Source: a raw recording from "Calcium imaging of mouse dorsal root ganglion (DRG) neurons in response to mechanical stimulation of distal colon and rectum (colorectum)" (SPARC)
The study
The authors remove mouse colorectum with its spinal nerves and dorsal root ganglia (DRG) still attached, keep them in 32–34°C Krebs solution, and stimulate the colorectum mechanically, then chemically, to find which sensory neurons respond and in which ganglia they lie.

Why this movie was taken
It is one of many routine recordings, not chosen for what it shows. It films a live L2 DRG of mouse 20200827 (zymosan group; sex and age not given) in widefield. VGLUT2 sensory neurons express GCaMP6f, brighter when calcium rises. The stimulus, read from the file name, is probably graded colorectal distension (15 to 60 mmHg); onset times are not recorded. Only a small share of a ganglion's neurons serve the colon. Left: fluorescence as deposited, reduced in size. Right: same field, aligned, each spot's rise over baseline relative to its surroundings (black none, white 6%), lightly smoothed; it hides field-wide changes, and focus shifts, movement or debris can light it up. 178 frames, one in 3 of 532, so brief events can be missed. No time stamps (complete recordings of this series last about 30–35 s); scale unknown.

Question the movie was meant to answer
Do any neurons in this ganglion change their calcium signal during the recording, and if so where and when?

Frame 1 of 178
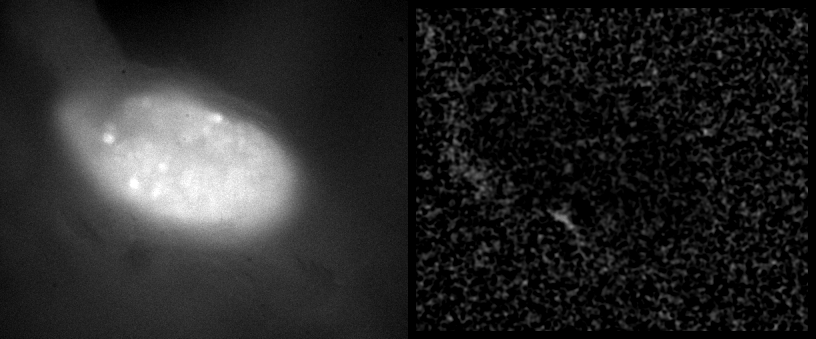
This L2 dorsal root ganglion packs sensory cell bodies into a compact oval, with what is probably its spinal nerve or a root leaving at one end. Each neuron sends one axon branch to the periphery and one to the spinal cord. When colorectal stretch opens mechanosensitive channels in a colon afferent's endings, spikes travel along the axon and can invade the soma, where voltage-gated calcium channels open and GCaMP6f brightens. Distension should therefore pick out single cell bodies, and probably few of them, since most L2 neurons serve other targets. Zymosan is used elsewhere to sensitise colon afferents, but this one recording cannot test that.

For now the ganglion looks quiet. The VGLUT2 neurons give a broad baseline glow, blurred together by light from cells above and below focus. A few somata stand out, perhaps because they are shallow, express more GCaMP6f or hold high resting calcium, perhaps from injury; brightness alone does not mean firing. None of them shows a clear rise over baseline. The strongest signal is a thin streak on the ganglion's long margin, with a faint diffuse band farther along that border. Neither is shaped like a soma, so slight tissue movement at the edge is likelier than neuronal activity.

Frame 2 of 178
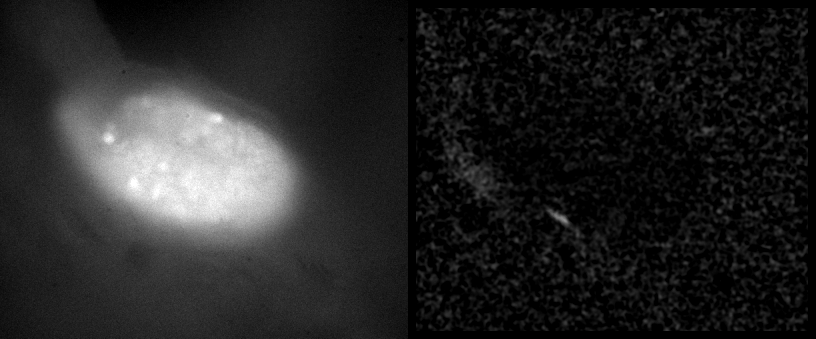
The ganglion stays quiet: no cell body separates from its neighbours as a calcium rise would make it do. The few bright somata look the same as before and show no rise over baseline, which fits high resting fluorescence better than firing. If this recording lasted the usual 30 to 35 s, only about 0.2 s has passed. In other neurons, GCaMP6f signals from a burst of spikes outlast such a gap, so a strong response starting in between would probably still be visible.

The streak on the long margin and the diffuse band beside it both persist, still following the border instead of filling a rounded soma. That supports a slight offset of the tissue edge from its baseline position, though a lit axon bundle cannot be ruled out. A very faint patch at one end of the ganglion recurs in roughly the same place, but it barely exceeds the noise, so I would not call it a response.

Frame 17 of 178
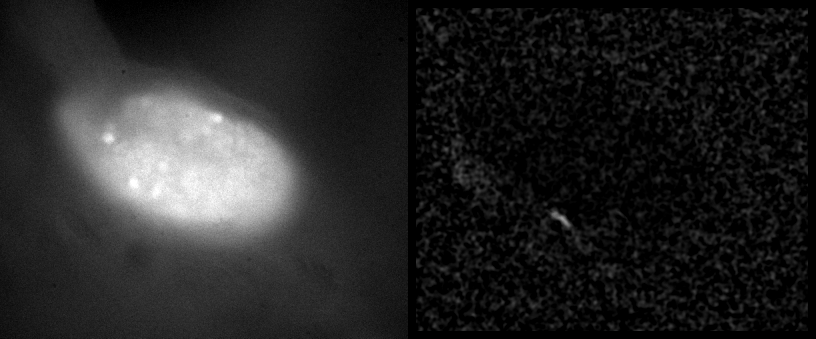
The ganglion's neurons remain at rest through roughly the next 3 s, if this recording has the usual length. No soma develops a rounded rise over baseline, and the few bright cell bodies hold their contrast against their neighbours, which further supports high resting fluorescence. Either effective distension has not yet begun, or no colon afferent here is driven hard enough for its soma signal to show. Deep or weakly responding cells could still be lost in the out-of-focus glow.

The streak on the long margin stays lit throughout without the rise and decay of a single calcium transient. Late in this interval the whole ganglion shifts by about a thousandth of its length and the streak does not follow, so a structure lying locally out of place fits it better than movement of the whole ganglion; sustained firing in an axon bundle is less likely. The diffuse band beside it is weaker by the end. The glow around the ganglion is fading on the opposite margin and the far end too, by about 1% relative to the cells, so the band is probably the strongest part of a fading halo and not active axons. The very faint patch noted earlier at one end does not last, so it was probably noise.

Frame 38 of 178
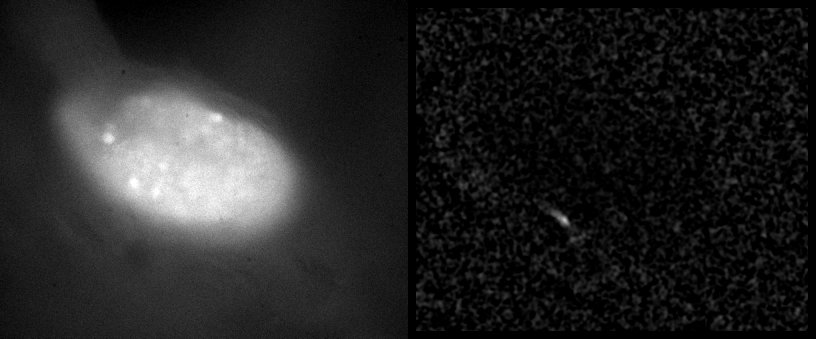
The ganglion's neurons stay quiet for roughly another 4 s, assuming the usual recording length. No cell body, including the few bright ones, develops a rounded rise that outlasts the flicker between frames. If distension has begun, its pressure may still be below the threshold of any colon afferent here, or the spikes may be too few to lift somatic calcium above the out-of-focus glow. With no onset time, silence cannot be read as insensitivity to stretch.

The margin streak is still lit at a nearly constant level, trailing along the border. Individual axons would carry spikes along their length far too fast to appear as such a lasting line, and a structure resting out of its baseline position explains it better, though sustained calcium in a bundle remains possible. The diffuse band keeps weakening. The glow round the ganglion's other margins declines with it, by about 3% since the start relative to the cells and nearly 5% at the band, so this is a slow fade of the whole halo. Uneven bleaching of out-of-focus light would do this, as could a slow focus drift; falling calcium along one nerve bundle would not dim the opposite side.

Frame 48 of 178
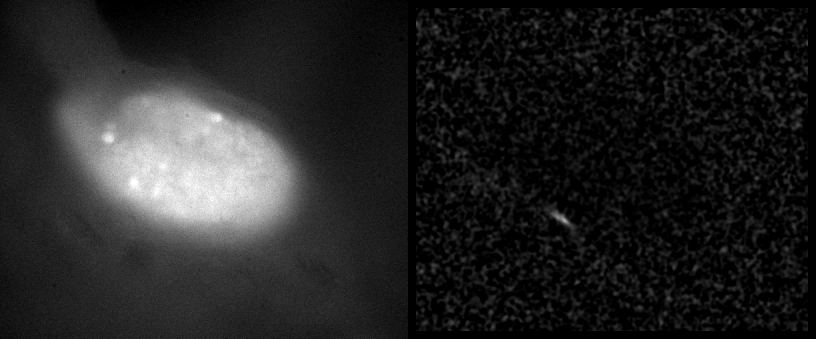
The ganglion's neurons still show no detectable response over roughly the next 2 s, if the recording has the usual length. No soma builds a rounded rise that carries over from one frame to the next; specks over the rest of the ganglion come and go like the background flicker. More than a quarter of the recording has now passed without a visible somatic response, but without a distension onset this cannot separate unstimulated neurons from ones below threshold or too deep to resolve.

The margin streak stays lit at the same strength along the same border. It has now lasted perhaps 9 s without a clear transient's rise and decay. In ganglia of this preparation, GCaMP6f usually returns to baseline within 1 to 2 s of a spike (PMC6513768), so axons would have to fire throughout to hold it up; a small displacement of a structure at the tissue edge is likelier. The diffuse band has sunk to about half its starting strength, continuing the slow fade of the glow around the ganglion.

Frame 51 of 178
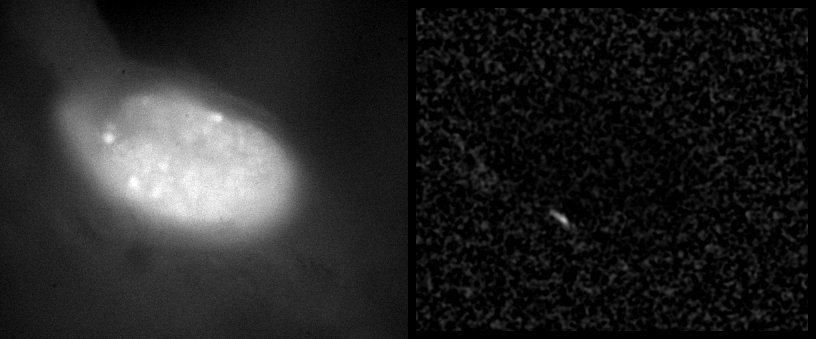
The ganglion's neurons remain quiet over about another half second, if the recording has the usual length. No soma gains a rounded rise that persists between frames, and the few bright cell bodies keep their contrast. A strongly driven colon afferent would probably hold its calcium up across these closely spaced frames, so a new robust response in a shallow, well-resolved cell is unlikely here; weak or deep ones could still be missed.

The margin streak persists almost unchanged, and the diffuse band flickers slightly clearer without reversing its slow decline. Both signals lie along one side, but a shift of the whole ganglion toward that side does not explain them: the ganglion has held its position for several seconds, and the glow beyond the opposite margin has dimmed since the start too, where such a shift would have changed the two sides in opposite directions. The band therefore looks like fading out-of-focus glow, and the streak like a separate, local feature of the margin.

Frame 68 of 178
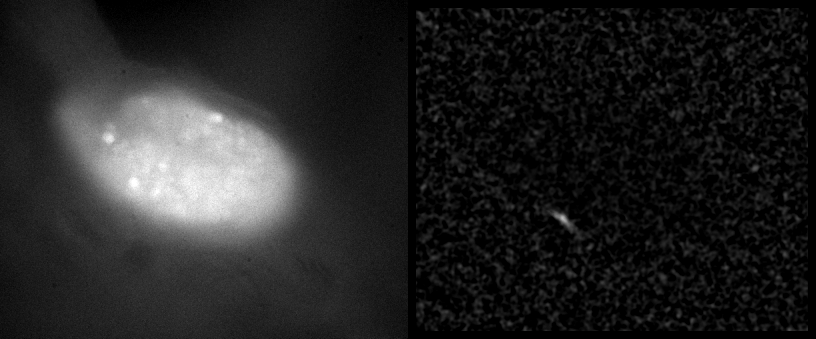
The ganglion's neurons still give no detectable response over roughly another 3 s, if the recording has the usual length. No soma builds a rounded rise that lasts from frame to frame, and the bright cell bodies keep their contrast. A faint speck in the latest frame lies beyond the ganglion's far end, where no cell bodies are visible, and has no precursor, so it is not evidence of a neuronal response.

The margin streak persists, wavering in length and ending with a slightly longer tail along the border, while the diffuse band sinks toward the background flicker. The two behave independently, as a local feature and a fading halo would. A small local displacement, perhaps of the capsule or a connective-tissue strand, fits the streak. Sustained calcium in a few axons remains possible, but nothing here resembles a transient.

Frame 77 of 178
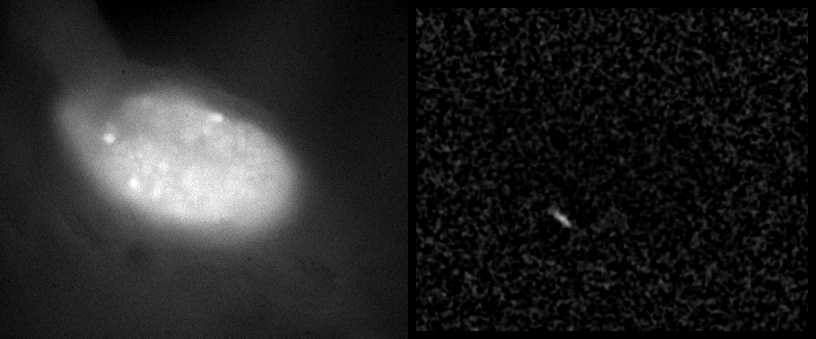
A faint, roughly rounded glow appears at the streak's margin over roughly 1.5 s, assuming the usual recording length, but it is poor evidence for a responding neuron. It sits on the ganglion's border beside a thin curved line that was already faintly present, and mottled glow wanders along the margin between frames. A deeper, out-of-focus neuron could look this diffuse. The fluorescence at that place, however, stays within about 0.1% of its earlier level relative to the rest of the ganglion, whereas single spikes in ganglia of this preparation usually add more than 3% in an identified soma (PMC6513768).

Over the same second or so the whole ganglion is displaced by about a thousandth of its length, which could subtly change the signal along any sharp edge. Movement or noise is therefore the likelier cause; a real response should persist or grow in one cell-sized place.

The bright somata hold steady, and the speck beyond the far end vanished at once, confirming noise. The margin streak shortens as its tail fades, while the diffuse band continues its decline. That still suits a local displaced structure better than one axonal transient.

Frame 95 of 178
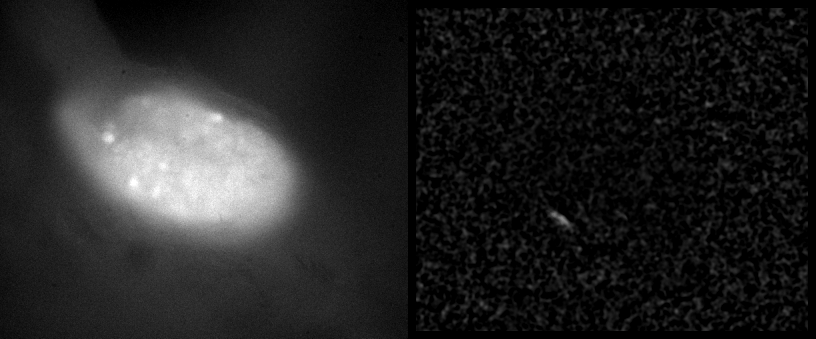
No neuron follows up the faint glow at the margin: over roughly 3 s (assuming the usual recording length) it breaks into mottled flicker and never settles into one cell-sized patch. In ganglia of this preparation, GCaMP6f usually returns to baseline within 1 to 2 s of a spike (PMC6513768), so its short life alone would not exclude a brief transient; the absence of any measurable brightening there does argue against one. No other soma develops a sustained rise, and the bright cell bodies keep their contrast. Just past the midpoint, the ganglion has still shown no convincing neuronal response.

The margin streak stays lit in the same place, wavering in shape and ending somewhat dimmer. Near the end of this interval the ganglion returns from its small displacement and settles slightly beyond its earlier position. The streak's dimming accompanies that movement, as a displaced structure easing back would produce. Falling calcium in a few axons could also dim it, but would not by itself explain the long, uneven persistence.

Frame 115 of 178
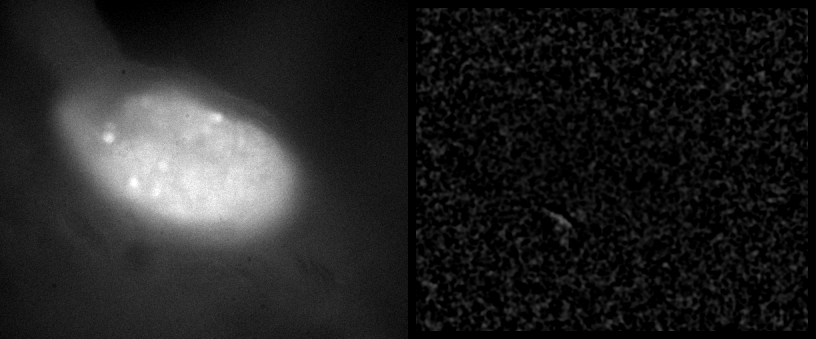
The tissue at the streak's margin begins to change over roughly these 3.5 s, if the recording has the usual length, while the rest of the ganglion's neurons stay quiet. Just inside the streak a very faint patch appears and strengthens slowly to about 1% above its earlier level, as the streak itself loses about 1.5% and ends thinner, with a fine tail along the border toward the nerve or root. A neuron starting to fire could brighten gradually, but neighbouring gain and loss are what a structure sliding along the edge would give. The attached nerve also begins to creep sideways relative to the ganglion, by about a thousandth or two of the ganglion's length, so part of the preparation is moving.

Deeper inside the ganglion, toward its far end, a spot smaller than a soma brightens by 1 to 2% after a dark fleck appears beside it. That pairing suits a speck of debris moving aside and uncovering the cells better than calcium in a neuron. The bright cell bodies keep their contrast. Nearly two thirds of the recording has passed without a convincing response, but with no distension onset I cannot tell unstimulated neurons from ones firing too weakly or lying too deep to show.

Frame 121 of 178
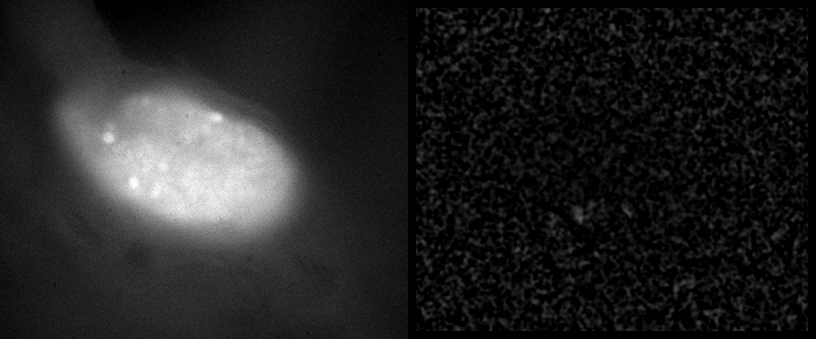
The structure at the streak's margin shifts abruptly, and this is more likely than one or two neurons starting to fire. Over roughly 1 s, if the recording has the usual length, the faint patch just inside the streak grows quickly, a smaller spot lights farther along the same side, and the streak fades almost away. The losses and gains are simultaneous: the patch climbs to about 2.5% above its earlier level while the streak's place drops nearly 5% below. A calcium rise in one soma should not darken its neighbour in step with it, but a strand sliding along the border would.

The attached nerve swings farther sideways relative to the ganglion over the same second, and a faint new smudge appears outside the ganglion where no cell bodies are visible. The bright somata keep their contrast, so the ganglion as a whole has not gone out of focus; the change is local. Distension could itself tug on the attached nerve, so movement and firing might coincide, and calcium accumulating in an out-of-focus soma could look like this patch taken alone. A calcium response should stay with a cell-sized patch and then decay; movement should leave several edges changed together.

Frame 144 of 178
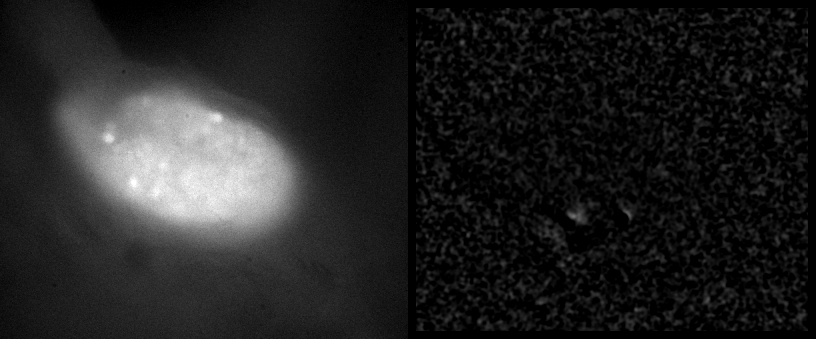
The ganglion's edge is probably shifting or changing focus, which weakens the case for the one or two responding neurons I suggested. Over roughly 4 s, if the recording has the usual length, the patch at the long margin brightens and then holds with small fluctuations, without a clear decay. Sustained firing could produce that plateau, but a second, diffuse patch appears just outside the ganglion, where no cell bodies are visible, and a zone of reduced signal separates the two and spreads along the border. Movement of a tissue edge, or of a capsule strand lying over it, would brighten some places and darken those beside them. Subtracting the surroundings may deepen the dark zone, but it would not explain the patch outside.

The smaller spot farther along the margin becomes a thin, curved line, more like an edge than a soma. The bright cell bodies stay steady. A calcium rise in a marginal neuron cannot be excluded beneath this movement, but no convincing response has emerged.

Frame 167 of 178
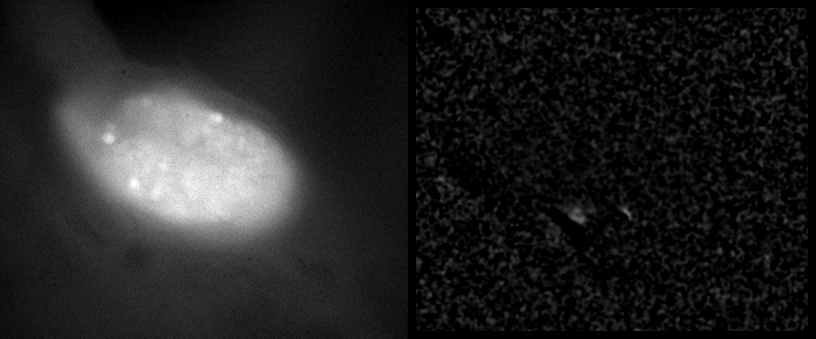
The ganglion's edge keeps its new arrangement, and I see no convincing neuronal response over roughly another 4 s, if the recording has the usual length. The marginal patch has now lasted perhaps 8 s without decaying. In ganglia of this preparation GCaMP6f usually returns to baseline within 1 to 2 s of a spike (PMC6513768), so a neuron would have to fire steadily throughout to hold this level. The patch also wavers in shape beside a zone of reduced signal that narrows into a slanting line along the border, as a displaced edge or capsule strand would look. The curved line farther along persists without rounding into a soma, and the patch outside the ganglion fades unevenly.

During this interval the whole ganglion is displaced by one or two thousandths of its length and starts back, yet the patch hardly changes. Displacement of the whole ganglion therefore does not explain it; a structure that has moved relative to the ganglion does. A broad dark zone along the border nearer the nerve or root continues the slow fading of the glow around the ganglion. The bright somata keep their contrast, so the cells remain in focus. A weak response in a marginal neuron could still be hidden.

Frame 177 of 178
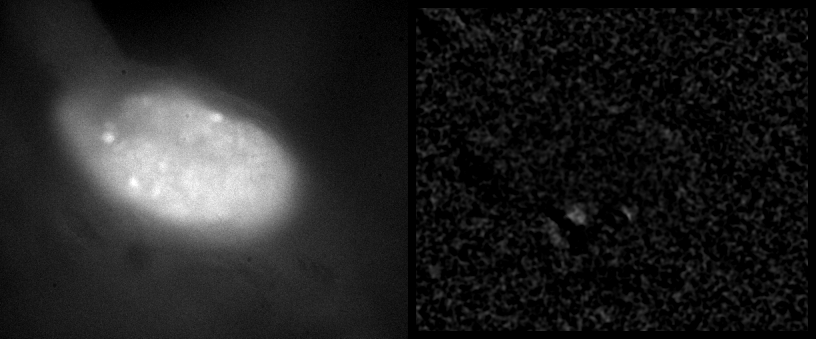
The ganglion reaches the end of the recording without a convincing neuronal response. Over this last interval, roughly 2 s if it has the usual length, the marginal patch persists and becomes more compact and rounded, so it looks more like a soma than before. A firing neuron there cannot be ruled out, but the patch has now lasted perhaps 10 s without a clear decay, and its partner just outside the ganglion strengthens again across the dark gap. A displaced edge or overlying capsule strand explains that pairing better than calcium in one cell. The curved line dims briefly and recovers, staying a line.

The attached nerve moves sideways again relative to the ganglion, by about two thousandths of the ganglion's length, and a faint slanting band lights over it near the edge of the field. Bright and dark stripes running along the nerve are what shifted fibre bundles would leave, so this is movement and need not involve axonal calcium. The brightest somata stay steady. Colon afferents here may have been unstimulated, below threshold, too deep or absent; the recording cannot say which.

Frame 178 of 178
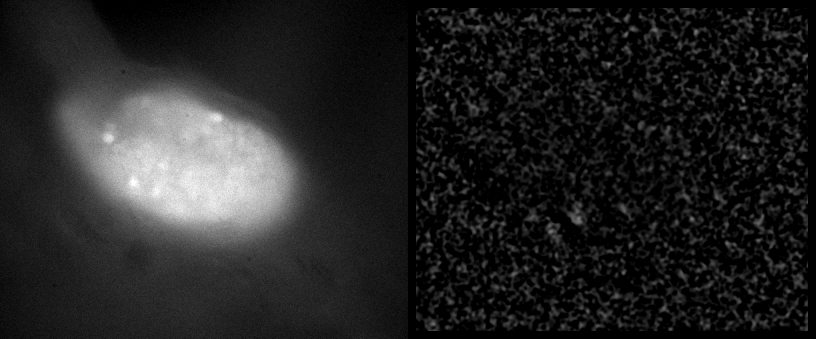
The ganglion's neurons show no new response in this final step, about 0.2 s if the recording has the usual length. Flicker strengthens everywhere, including outside the ganglion where there are no cell bodies, just as in the first frame, so it is noise from less smoothing at the ends of the recording and not a burst of firing. The bright somata keep their contrast.

The marginal patch, its partner across the dark gap and the curved line all remain at about their previous strength beneath this noise. The patch's raggeder outline here is within the noise, so it says nothing new about whether a soma lies there; its long plateau and its pairing with loss alongside still favour a displaced edge or capsule strand.

Overall, no neuron here convincingly changes its calcium. The clearest signals, along one margin, are probably movement of a strand or edge, since the attached nerve shifted at the same time. A weak, brief or deep response could have been missed, and without a distension onset this silence does not show that L2 lacks colon afferents.

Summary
In an L2 ganglion, a colon afferent stretched at its endings should send spikes past its cell body, where calcium entry brightens GCaMP6f. Distension should therefore pick out a few rounded somata that rise and then decay. Times here assume a recording of about 33 s. VGLUT2 neurons give a broad, blurred glow, and a few bright somata hold steady throughout, probably from high resting fluorescence. From the start, a streak lights one long margin. A diffuse band nearer the nerve or root fades steadily, along with the glow around the other margins, so it is probably a fading halo. A faint glow at the margin at about 14 s has no measurable brightening behind it. From about 17 s the attached nerve creeps sideways and a patch just inside the streak begins to build. At about 22 s the streak's place darkens as the patch and a curved line farther along it brighten together. The patch then stays about 3% up to the end without decay, beside a dark gap and a partner outside the ganglion. Local tissue movement explains this sequence better than firing.

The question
No neuron convincingly changes its calcium signal, so I can give no responder's location or onset. The movie answers the question only partly. It argues against a strong response in a shallow, well-resolved neuron: artificial cell-sized transients of 3%, about what a single spike gives in such ganglia (PMC6513768), could be recovered here every time, but those of 1% mostly could not. Weak, very brief or deep responses could be missed. The best candidates are the faint glow at frame 77, where fluorescence does not measurably rise, and the marginal patch, which starts at about frame 94, jumps around frame 117 and remains through frame 178. A small spot deeper in the ganglion that brightens from about frame 105 is smaller than a soma and is probably debris moving aside. In these ganglia GCaMP6f usually returns to baseline within 1 to 2 s of a spike (PMC6513768), and in an L6 recording of this series one rounded soma rises and then falls by about three quarters within 2 s. The marginal patch does neither, although a steadily firing marginal soma could be hidden there. Without a distension onset, this silence does not show that L2 lacks colon afferents.

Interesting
1. The margin streak gives way to a dark gap at about the same place, flanked by two bright patches (frames 77, 144 and 178). A capsule strand or small vessel may have shifted; falling calcium in a thin axon bundle would not readily explain the outer patch. Another recording of this ganglion also starts with a streak there that later fades, so the structure seems prone to move. I am fairly confident of movement, but unsure of the structure. Vessel and nerve labels, a calcium-insensitive reference fluorophore and focal stacks would test this.

2. The marginal change builds from about 17 s and jumps at about 22 s, as the attached nerve moves sideways while the rest of the ganglion keeps its shape and focus. I am confident that the two coincide. Distension may have tugged on the nerve, or the bath may have drifted; I have low confidence in a link to the stimulus. Synchronised pressure records, and repeats with nerve conduction blocked, would separate mechanical coupling from firing.

3. A few somata stay much brighter than their neighbours. They may express more GCaMP6f, lie shallower, or hold high calcium after injury. I am confident they are brighter, but not of the cause. The core of one reaches the ceiling of the raw image as shown, so a further rise there could be hidden in that view. Ratiometric calcium imaging, a viability dye and a final depolarisation with high potassium would help distinguish these.

